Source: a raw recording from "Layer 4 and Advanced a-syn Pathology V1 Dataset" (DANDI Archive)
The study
Alpha-synuclein preformed fibrils, which seed Lewy-like aggregates, were injected into mouse primary visual cortex (V1), and neuronal calcium was imaged there in vivo, in layer 4 at 3-6 months after injection and in another mouse line at 11-13 months.

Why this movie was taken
It is one of many runs, spontaneous or with visual stimulation, collected to follow activity. This is a spontaneous run in live Scnn1a-Cre:GCaMP8s mouse 1459, 3 months after injection; whether it received fibrils or was a control is not stated. Two-photon imaging of GCaMP8s, mainly in layer 4 excitatory neurons, which brightens when they fire; aggregates are not labelled. Left: fluorescence, fixed contrast. Right: same field, rise above each pixel's 30th percentile in this clip (dF/F, 0% black to +88% white); fine speckle is noise, embossed edges are tissue motion. Raw frames 1335-1934 of 3000 at 10 Hz, 4 averaged per frame (0.4 s), 0 to 59.6 s of the clip, so brief events are blurred in time. Frames were rigidly aligned, resized and smoothed; bleaching was not corrected. Depth and scale are not recorded; the picture may be rotated or mirrored.

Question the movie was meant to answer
Which cells, if any, change in calcium signal without a recorded stimulus, when, and are any changes isolated or shared across the field?

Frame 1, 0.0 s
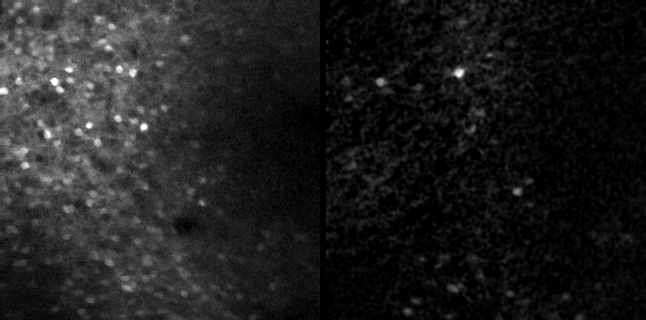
Layer 4 excitatory neurons of the visual cortex are in a sparse, mostly quiet state as the clip opens. In this mouse they carry GCaMP8s, which brightens when spikes open voltage-gated channels and calcium enters the cell body, then dims as calcium is pumped out. Packed round somata sit in a diffuse glow of dendrites and axons, and the dark, signal-free spot is probably a blood vessel. The tissue fades toward one side, probably from uneven expression, optical access or focal plane, so silence there is hard to judge.

Layer 4 normally receives thalamic visual input plus strong recurrent excitation. With no recorded stimulus, firing should reflect ongoing thalamic and cortical drive and brain state. The run asks whether that firing is private or shared; fibril effects cannot be judged here, since treatment is unknown and aggregates are unlabelled.

Right now one neuron stands well above its own baseline, a second in the same densely labelled region is moderately raised, and a few scattered cells, including one near the dim border, are weakly raised. Several of the brightest somata show little rise, so their brightness more likely reflects indicator level or resting calcium than current firing. The neuropil shows no broad rise, arguing against a field-wide event at this moment.

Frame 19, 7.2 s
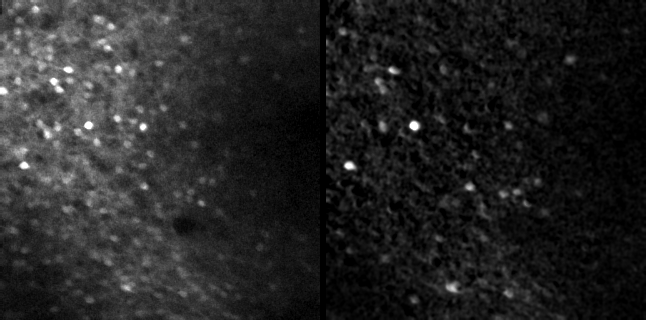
Activity passes from one small set of layer 4 neurons to another, each on its own schedule. The neuron that stood highest at the start dims over about 2-3 s, as expected when spiking stops and calcium is cleared, and its moderately raised neighbour is back near baseline by 3.6 s.

By 1.2 s two other neurons have risen. One climbs further and stays high to 7.2 s; GCaMP8s normally decays well within a second or two after brief firing, so this cell is probably spiking repeatedly. The other rises, dips at 4.8 s and recovers while the first stays high, so their similar onset does not mean a locked pair. A third, nearer the dim border, jumps from faint to the display ceiling between 2.8 and 3.2 s, with a one-frame glow in nearby dendrites and axons. It loses about half its signal by 4.4 s and then fluctuates, which fits a brief spike burst followed by weaker firing.

Both early risers were already fairly bright somata, so resting brightness did not mark them as inactive. The faint meshwork late on could be a small neuropil rise or tissue motion; no clear, lasting field-wide event occurs.

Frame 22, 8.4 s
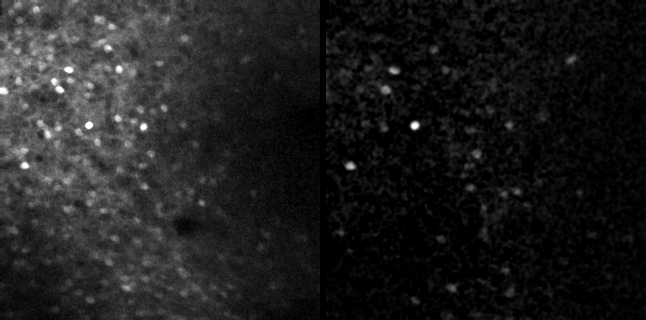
Activity in layer 4 is winding down in most of the raised neurons, while a few keep to their own schedules. The two strongest neurons part ways: one stays at or near the display ceiling, consistent with continued spiking, although the ceiling could hide changes in its rate. The other dims from about 7.6 s, probably as firing slows and calcium clearance outpaces entry. A neuron near the lower edge and another in the middle of the field also fade steadily over about a second.

Two close neighbours in the densely labelled region differ as well: one falls back while the other brightens by 8.0-8.4 s, so proximity does not enforce shared firing. A weaker cell becomes clearer only at 8.4 s.

The faint background glow falls mostly by 7.6 s, alongside the fading somata. A small drop in shared input could explain this, but a slight focus or motion shift is equally plausible. Cells moving against the trend argue against a purely optical cause.

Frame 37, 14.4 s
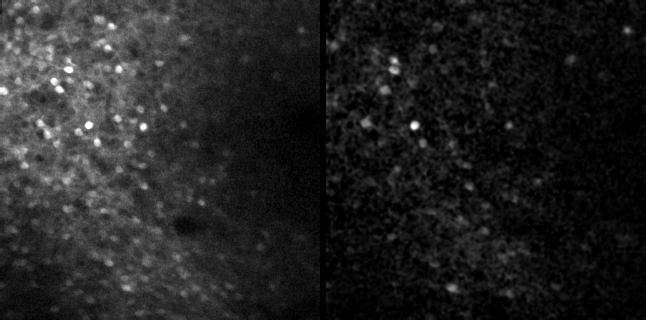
Layer 4 activity keeps changing hands, with two moments when several neurons rise together. The most persistent neuron still leads; it dips at 12.4-12.8 s and recovers by 13.6 s, as expected if repeated spiking, not one slowly clearing calcium load, sustains its signal. The second strong neuron fades to baseline by about 12.4 s, and a dense-region neuron that had been strong around 11 s fades over the same second.

At 12.8 s a loose mid-field group is active at once. Two neurons that were near baseline at 12.0 s have switched on, one of them beside the persistent cell, as a third that had been moderately raised peaks. Two of the three fade within about a second, while the cell beside the persistent one flickers on to 14.0 s.

A neuron deep in the dim zone switches on by 10.4 s and stays raised, so at least some cells there are active and detectable.

At 14.4 s two neurons in the dense region that had faded recover as an adjacent cell lights up, with a faint neuropil rise. Shared local input or recurrent excitation could explain either group, but chance overlap remains possible.

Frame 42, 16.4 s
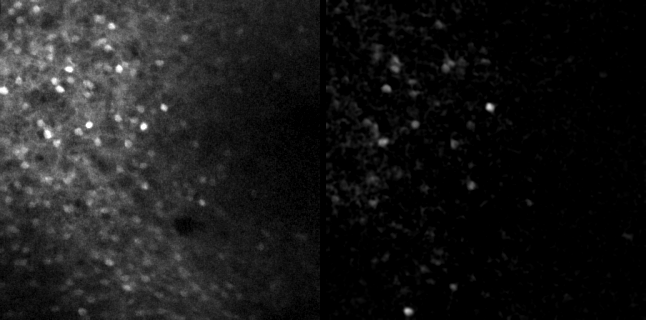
The leading role passes between layer 4 neurons as a weak, widespread rise in surrounding dendrites and axons comes and goes. The long-active neuron finally fades from 15.2 s and is only weakly raised by 15.6 s, probably because its sustained firing slowed and calcium clearance took over. Near the dim border, another neuron jumps from faint to strong between 14.8 and 15.2 s, peaks around 15.6-16.0 s, then starts to decline; this abrupt onset suggests a spike burst. A lower-edge neuron follows at 15.6 s and stays high.

The neuropil is most broadly raised at 15.2 s, about 8% above its usual level in the labelled tissue, as a second neuron far out in the dim zone flares, and it sinks by 16.4 s. Shared synaptic input is plausible, but the former leader and the first deep dim-zone cell fall during this rise, so any shared drive does not recruit every cell. From 16.0 s the dim zone also darkens, to about 7% below its usual level, while somata stay in place and sharp, so a field-wide loss of light probably adds to the drop.

The dense-region group stays moderately raised for about 2 s but does not grow into a local wave.

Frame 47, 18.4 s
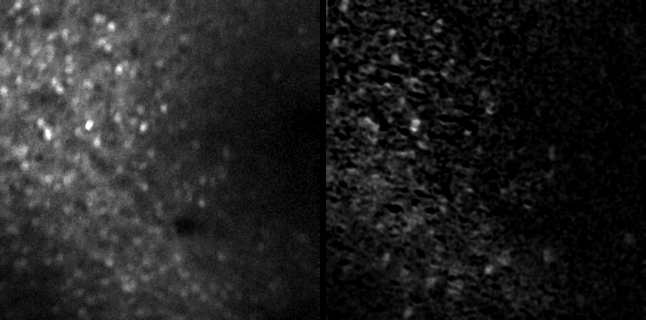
Layer 4 moves from an apparent lull into a broader rise, probably accompanied by movement of the animal. By 17.2 s most of the dense-region group and its neuropil have fallen close to baseline, but fluorescence is also about 10% low in the dim zone and only 5% low in the dense region, with somata still sharp, so part of this lull is probably lost light and not lost firing. One already bright soma goes the other way, climbing from weakly raised to strong by 17.6 s, probably through repeated spiking. A corner neuron also switches on by 17.2 s, while the border and lower-edge neurons decline over about a second, as expected when firing slows and calcium is cleared.

From 17.6 s neuropil brightens across the lower part of the labelled tissue, and a neuron below the vessel rises with it, peaking near 18.0 s. Because this starts while somata are still fairly sharp, some shared synaptic input is plausible. In other mouse V1 studies running changes the activity of only some excitatory neurons, fewer in darkness than during visual stimulation, in layer 4 as in layer 2/3 (PMC5030095), so a link is possible but untested here.

At 18.4 s tissue motion smears the somata, so the widespread texture and the apparent fading of bright cells cannot be read as firing changes.

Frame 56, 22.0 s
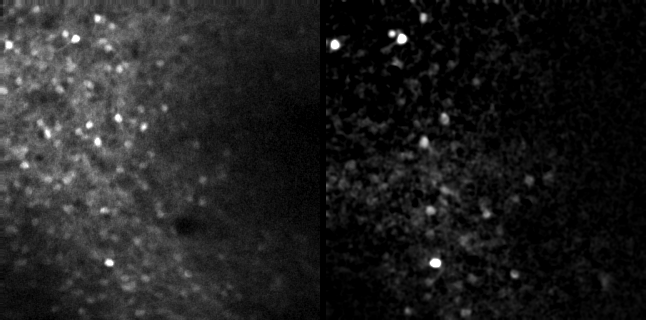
Layer 4 switches on a scattered set of neurons almost at once, probably while the animal is still moving. Somata are sharp again at 19.2 s with the surrounding dendrites and axons broadly elevated through 19.6 s, which strengthens the case for some shared input. The glow collapses at 20.0 s and returns at 21.2 s, when the tissue is furthest from its resting position.

Individual neurons keep different schedules before that. A neuron at the dim border is strong at 19.2-19.6 s and fades by 20.8 s, whereas a lower-edge neuron stays high until about 20.8 s, probably through repeated firing. One of two upper neighbours is strong from 19.6 s, and a top-edge neuron follows at 20.4 s. The bright soma active since 17.6 s subsides.

Between 20.8 and 21.2 s three widely separated cells, a lower neuron, a far-edge neuron and the second upper neighbour, all go from weak or moderate to the display ceiling; two mid-field cells build more slowly. The second upper neighbour was already visible as a dimmer soma, and a process of it lights up too, so calcium entry explains its change better than a soma moving into focus. Silent neurons lie between these cells, which fits a common drive reaching a few responsive cells better than a spreading wave. Displacement may exaggerate the abruptness, and chance overlap remains possible.

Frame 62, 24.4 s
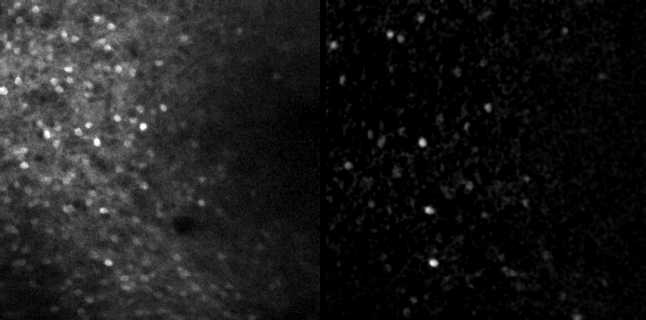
The co-active group in layer 4 breaks up cell by cell, interrupted by a brief, weak shared rise. The far-edge neuron stays at the ceiling until about 23.2 s and is only moderate by 24.4 s. Of the two upper neighbours, the one that switched on later fades sooner, leaving its longer-active partner clearly ahead by 24.4 s, so they share neither onset nor decay. The lower neuron stays near the ceiling to about 23.2 s, then fades only partly, probably because its repeated firing slows rather than stops. These cells stay bright as the tissue moves back toward its resting place, which supports genuine firing.

At 23.2 s neuropil brightens across much of the labelled tissue after a low at 22.8 s. Two mid-field neurons strengthen to about 23.6 s, and a previously quiet neuron deep in the dim zone switches on, with a weaker one nearby. Shared input could explain this, and the upper cell declining through it argues against uniform recruitment; the tissue is still displaced at 23.2 s, so motion may add to the glow.

By 24.4 s neuropil is near baseline, and only a few scattered somata remain clearly raised.

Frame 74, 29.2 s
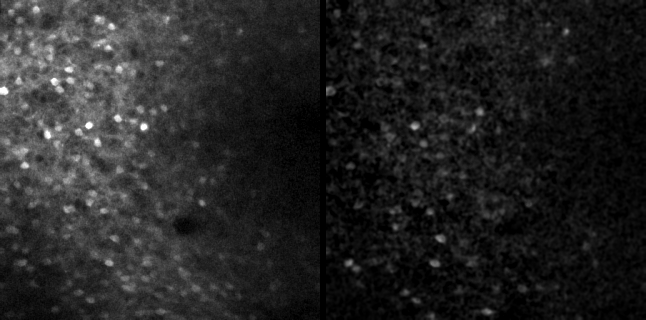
Layer 4 drops from a few persistently active neurons into a quieter spell, then a broad, shallow brightening appears over its dendrites and axons. The lower neuron is near the ceiling until 25.2 s and declines gradually to faint by 28.4 s. This is slower than GCaMP8s usually clears after brief firing, so its spiking probably tapers; it partly recovers at 29.2 s. A mid-field neuron dims and rebuilds by 26.8-27.6 s before sinking, suggesting renewed firing, while another lights up only around 26.0 s.

In the dense region, one soma rises from 26.0 s and fades after 28.4 s, just as a close neighbour switches on and strengthens, another handover rather than joint firing.

The glow rises weakly in the lower tissue at 26.0 s, falls by 26.8 s, then climbs from 28.4 s and is broad at 29.2 s, when several scattered somata join. Somata stay sharp and the tissue is still, so motion and focus are unlikely causes. The dim zone brightens at least as much as the dense region, about 8% against 5%, so a field-wide change in light explains the glow as well as shared synaptic input does. In mouse V1, blood absorption shifts even a calcium-independent marker, though by only about 1% on average at running onset (PMC12119086). Few somata respond, so any shared drive recruits sparsely.

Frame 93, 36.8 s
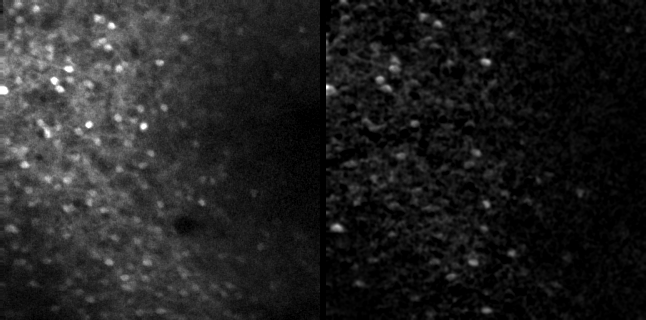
Layer 4's shallow shared brightening dips and returns for about two seconds, after which small groups of neurons take over. The glow is weak at 30.4 s, when the dense-region soma that switched on late is still active and a dim-zone neuron strengthens. It comes back at 30.8 s and holds over the whole field to about 32.4 s, again at least as strongly in the dim zone, so its neural share stays uncertain; that soma fades by 31.6 s as a lower-edge neuron flares.

From 32.8 to 33.2 s the glow lingers mainly in the dense region, where three close neighbours are raised together. One has led since about 32.0 s, its partners join at 32.8-33.2 s, and it stays high to 36.0 s while they weaken. The tissue is still, so this is real firing: shared input or recurrent excitation may join the cells, but each cell's own firing sets its timing. A bottom-edge neuron is near the ceiling at 34.0-34.4 s and falls by 36.8 s; a lower neuron peaks later, near 35.6 s, with no sign of a wave linking them.

A second broad rise, about 8% in labelled tissue and dim zone alike, peaks at 36.0 s. At 36.8 s several upper cells, including a close pair, look newly raised. Streaked neuropil and slightly smeared somata show tissue movement, so some of these rises may not be firing.

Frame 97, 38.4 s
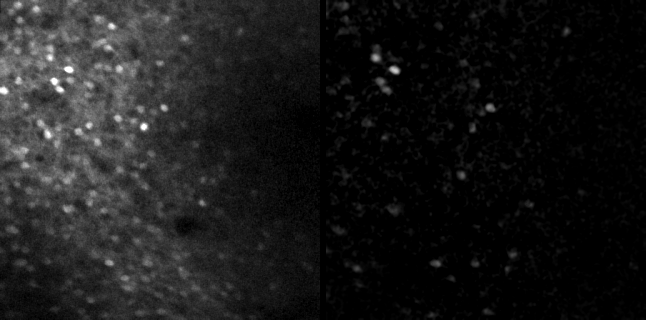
Layer 4 produces its clearest local co-activation so far, within a brief shared rise. At 37.2 s dendrites and axons brighten across much of the labelled tissue while a tight cluster of dense-region neurons strengthens and a neuron in the dim zone switches on. Another near the dim border becomes strong by 37.6 s. Common input to scattered cells, amplified by recurrent excitation within the cluster, is plausible. Displaced rims at 37.2 s and streaking at 38.0 s mean motion probably adds to the background rise.

Neuropil returns close to baseline by 38.4 s, but several cluster somata remain raised and sharp. That supports real firing, including in the close pair left uncertain at 36.8 s. Their durations differ: one of the lower pair leads at 37.2 s and then weakens, its neighbour above stays strong, and a separate soma just below the cluster fades by 38.4 s. Meanwhile, an upper neuron raised at 36.8 s declines through the shared rise, so recruitment remains selective.

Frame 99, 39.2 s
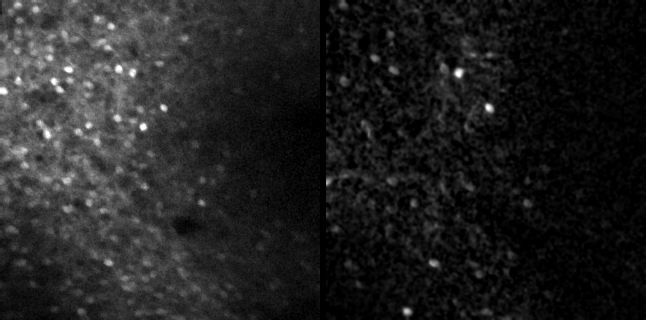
Layer 4 hands activity from the dense-region cluster to separate neurons nearer the dim border as another weak, shared rise begins. The cluster's four raised somata weaken together from 38.4 s: the lower pair is nearly at baseline by 39.2 s, while the upper pair remains modestly raised. Whatever drive or recurrent excitation sustained the cluster has probably subsided, leaving calcium clearance to dominate. A mid-field neuron also drops out by 38.8 s.

Meanwhile, the border neuron strengthens by 38.8 s and stays high. The upper neuron that was the strongest cell when the clip opened fires again after a long quiet spell: it is moderately raised at 38.8 s and at the ceiling at 39.2 s, suggesting a spike burst that continues or builds, while its close neighbour rises only weakly. A bottom-edge neuron that was active earlier also rejoins at 38.8 s, far from both. Part of the turnover is therefore the same cells firing again.

Neuropil brightens first in patches of the upper and middle tissue, then more broadly by 39.2 s. Shared input is plausible, although thin, crescent-like edges suggest slight motion adds to it. The cluster's decline during this rise again argues against uniform recruitment.

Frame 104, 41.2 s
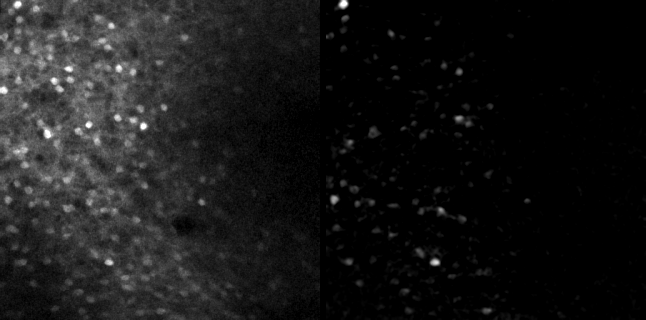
Layer 4 activity passes from the upper and border neurons to a lower neuron and then a corner neuron, while the shared rise fades. Neuropil is broadly raised at 39.6 s, when the upper neuron is still near the ceiling and its close neighbour strengthens. By 40.0 s the upper and border neurons have dropped, as expected when spiking slows and calcium is cleared, and the lower neuron is near the ceiling. It stays high to 40.8 s, probably through repeated firing, and weakens at 41.2 s. The corner neuron goes from moderate at 40.4 s to the ceiling at 40.8 s, suggesting a spike burst.

From 40.8 s many small somata look weakly raised as the background darkens, first in the upper tissue and dim zone and then everywhere by 41.2 s, when the dim zone is about 10% below its usual level and the dense region about 8%. Somata stay in place and as sharp as before, which argues against a focus shift; a passing field-wide loss of light, perhaps with real quieting of neuropil, fits better. The small somata stand out mainly because their surroundings dim more than they do, so this pattern should not be read as synchronous recruitment or as complete loss of shared input.

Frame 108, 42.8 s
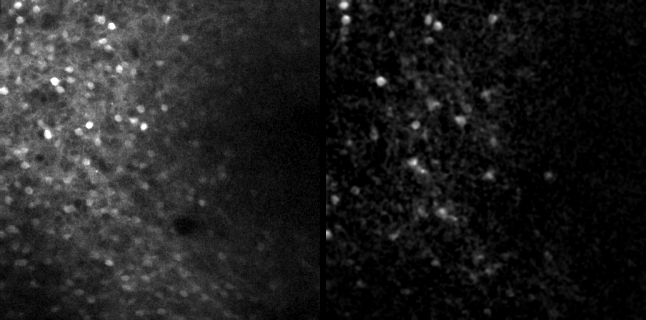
Layer 4 comes out of the low with a new set of neurons active, while part of the surrounding recovery is probably returning light. At 41.6 s the background reaches its darkest point, about 10% below its usual level in labelled tissue and dim zone alike, and most of the small, weakly raised somata vanish with it. Somata keep their place and sharpness through the fall and the recovery, so a passing loss of light, perhaps with quieter neuropil, is likelier than a change of focal plane.

The corner neuron stays high throughout, consistent with continued spiking, whereas the lower neuron declines to nearly baseline by 42.8 s as calcium clearance takes over. A dense-region soma climbs from weak at 42.4 s to strong at 42.8 s, and a close mid-field pair emerges at 42.4 s and strengthens. One top-edge neuron rises by 42.0 s and its neighbour catches up by 42.8 s, when the cell beside the corner neuron is also strong.

These cells far outshine the returning neuropil, so genuine firing is likely. Their overlapping onsets could reflect shared input, but cells firing independently could also overlap.

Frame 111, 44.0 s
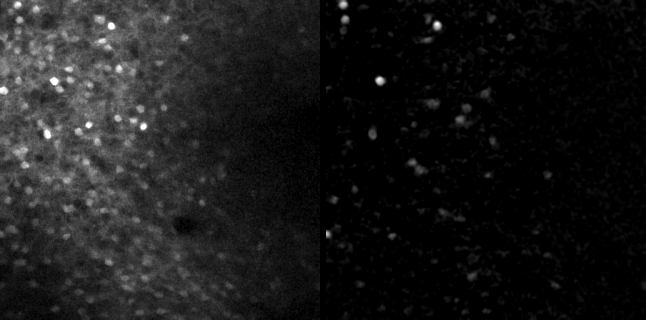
Layer 4 narrows from a loose, shared activation to two dominant neurons as the surrounding dendrites and axons quiet. The dense-region soma that had been climbing reaches the ceiling by 43.6 s. One of the two top-edge neighbours also intensifies to near the ceiling by then, while its partner drops to weak. Both leaders remain high at 44.0 s, probably through continued spiking. The partner's fall again shows that close cells with overlapping onsets do not share a duration.

The mid-field pair holds until 43.2 s, then fades together over the next 0.8 s, as expected if firing slows and calcium clearance dominates. The corner neuron and its neighbour weaken from 43.6 s but stay raised. A neuron nearer the dim border strengthens at 43.2-43.6 s before falling back.

Neuropil thins, partly persists through 43.6 s, and is near baseline by 44.0 s. Waning shared input could explain this, but the dim zone darkens by about 3% as the labelled tissue falls by about 5%, with somata still sharp, so a small field-wide loss of light may exaggerate it. The two leaders are too strong to be explained by that.

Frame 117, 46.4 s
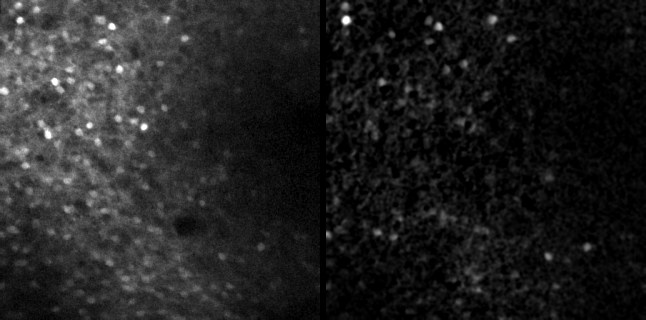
Layer 4 hands the lead from its two dominant neurons to one of the corner pair and to two cells in the dim zone, as a weak shared rise returns. The dense-region leader stays strong to 44.8 s, is only moderately raised by 45.6 s and weak by 46.4 s; this gradual decline suggests tapering spiking followed by calcium clearance. The top-edge leader drops sooner, then holds at a moderate level.

In the corner pair, the cell farther from the edge strengthens from 44.8 s and reaches the ceiling by 46.4 s as its partner fades, another exchange between neighbours. Beyond the vessel, one dim-zone neuron rises by 45.2 s and stays raised; a nearby one follows at 46.0-46.4 s, so any shared drive does not start them together.

Neuropil brightens first in the lower tissue at 44.4 s, then broadly at 44.8 s and again by 46.4 s. Shared input is plausible, but streaking at 45.2 s shows tissue motion that may shape this fluctuation.

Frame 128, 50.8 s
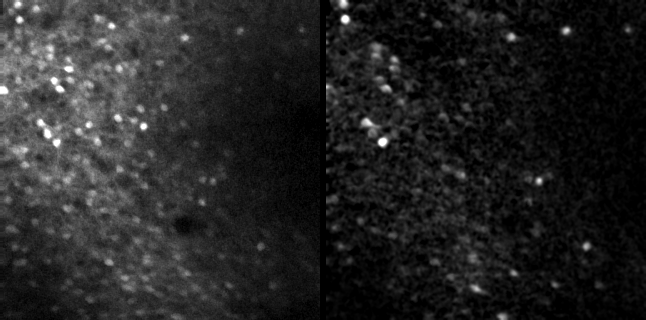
Layer 4 shifts from scattered bursts to a second local co-activation in the dense region. Two lower-tissue neurons are strong at 47.2 s and fade by 48.8 s, as calcium clearance takes over. One corner neuron stays at the ceiling, consistent with repeated spiking; its partner rejoins by 48.0 s, so their exchange was not exclusive.

In the dense region, one soma peaks at 47.2 s, weakens, then recovers by 50.0 s as several neighbours become raised. A lower soma builds from 49.2 s to the ceiling at 50.8 s, and a close neighbour strengthens from 50.0 s, while another nearby cell peaks at 48.8 s and drops out. Shared input amplified by recurrent excitation is plausible, with cell-specific timing.

By 50.8 s a border neuron and a far dim-zone neuron have switched on as neuropil rises. These distant onsets favour some common drive, though smeared somata show motion contributing to the background.

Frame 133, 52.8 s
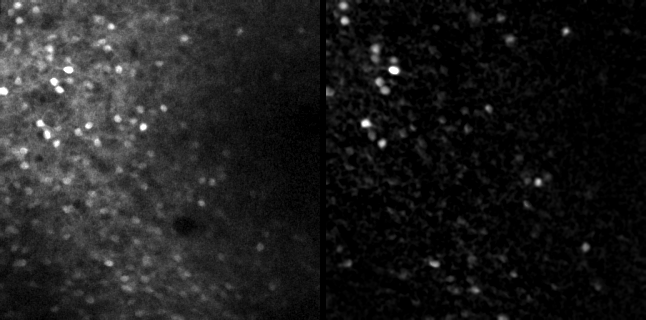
Layer 4's dense-region co-activation peaks and outlasts the shared rise around it, while the lead passes between neighbouring cells. At 51.6 s about one in eight detectable somata across the field is raised, more than at any earlier time. The lower soma, at the ceiling at 50.8 s, is weaker by 52.0 s as its firing probably slows. The neighbour just above it stays near the ceiling to 52.4 s. Between 51.2 and 51.6 s the upper pair and a close neighbour step up together, but one of the pair had already been at the ceiling around 50 s, so this is renewed and not first firing. That cell fades by 52.4 s while its partner stays at the ceiling, probably through continued spiking. Shared input or recurrent excitation could supply the common step, with each cell's own firing setting how long it lasts.

Neuropil is broadest at 51.2 s, when smeared somata implicate motion, lingers in the lower tissue to 52.0 s and is near baseline by 52.8 s. The cluster remains sharp against that dark background, so its activity is not a motion effect. The long-active corner neuron declines to moderate, the far dim-zone neuron stays raised, and the familiar neuron near the dim border reactivates at 52.0 s.

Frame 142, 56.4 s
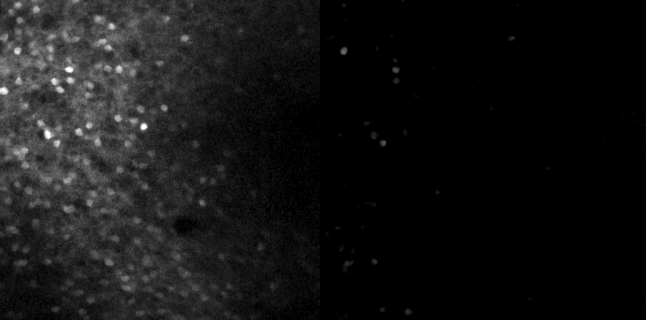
Layer 4's dense-region co-activation winds down through a last local rise, and the near-silence that ends this interval is probably partly lost light. The upper-pair leader stays near the ceiling to about 54.4 s, is moderate by 55.2 s and weak at 56.4 s, probably as repeated spiking tapers and calcium is cleared. The lower group's leader has already dropped by 53.6 s, so the cells again end separately. The border neuron climbs from moderate to the ceiling by 53.6 s and then declines, while a mid-field neuron below the cluster flares briefly near 54.0 s.

Neuropil rises at 53.6 s mainly in the densely labelled upper tissue, about 6% against 1% elsewhere, and lingers there to 54.4 s. From 55.2 s the whole field darkens, lower tissue and dim zone first, to about 15% below its usual level everywhere by 56.4 s. Somata stay in place and sharp, which argues against a focus shift; they lose less contrast than their surroundings lose light, so real quieting of neuropil may contribute. Against this fall, a soma near the upper corner brightens by about a quarter between 53.2 and 56.4 s, so it is probably firing. One below the fading leader gains less, mostly by 54.0 s.

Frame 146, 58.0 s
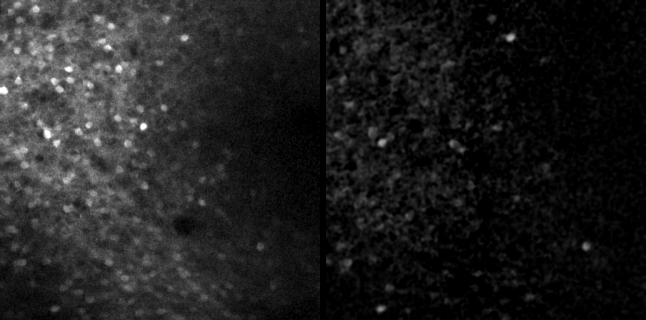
Layer 4 leaves the near-silence with a few separate neurons firing as its dendrites and axons brighten again, although the first part of that recovery is probably returning light. Fluorescence comes back by similar fractions in labelled tissue and dim zone by 57.2 s, with somata sharp and in place throughout. Only afterwards does the dense region brighten further, to about 4% above its usual level at 58.0 s while the dim zone merely regains its own, which fits a local neuropil rise better. The upper-corner soma dims as everything around it brightens, so its earlier rise was probably its own firing, now tapering; the soma below the former leader changes little.

An upper neuron near the dim border strengthens by 57.2 s and stays high, while one of two bottom-edge neighbours brightens as the other fades. A dense-region soma and a mid-field neuron jump together at 57.6 s; the first holds while the second weakens by 58.0 s. A dim-zone neuron switches on only then.

Neuropil spreads from patchy to broad between 57.2 and 58.0 s. Shared input is plausible, but the staggered, sparse somatic onsets again suggest selective recruitment.

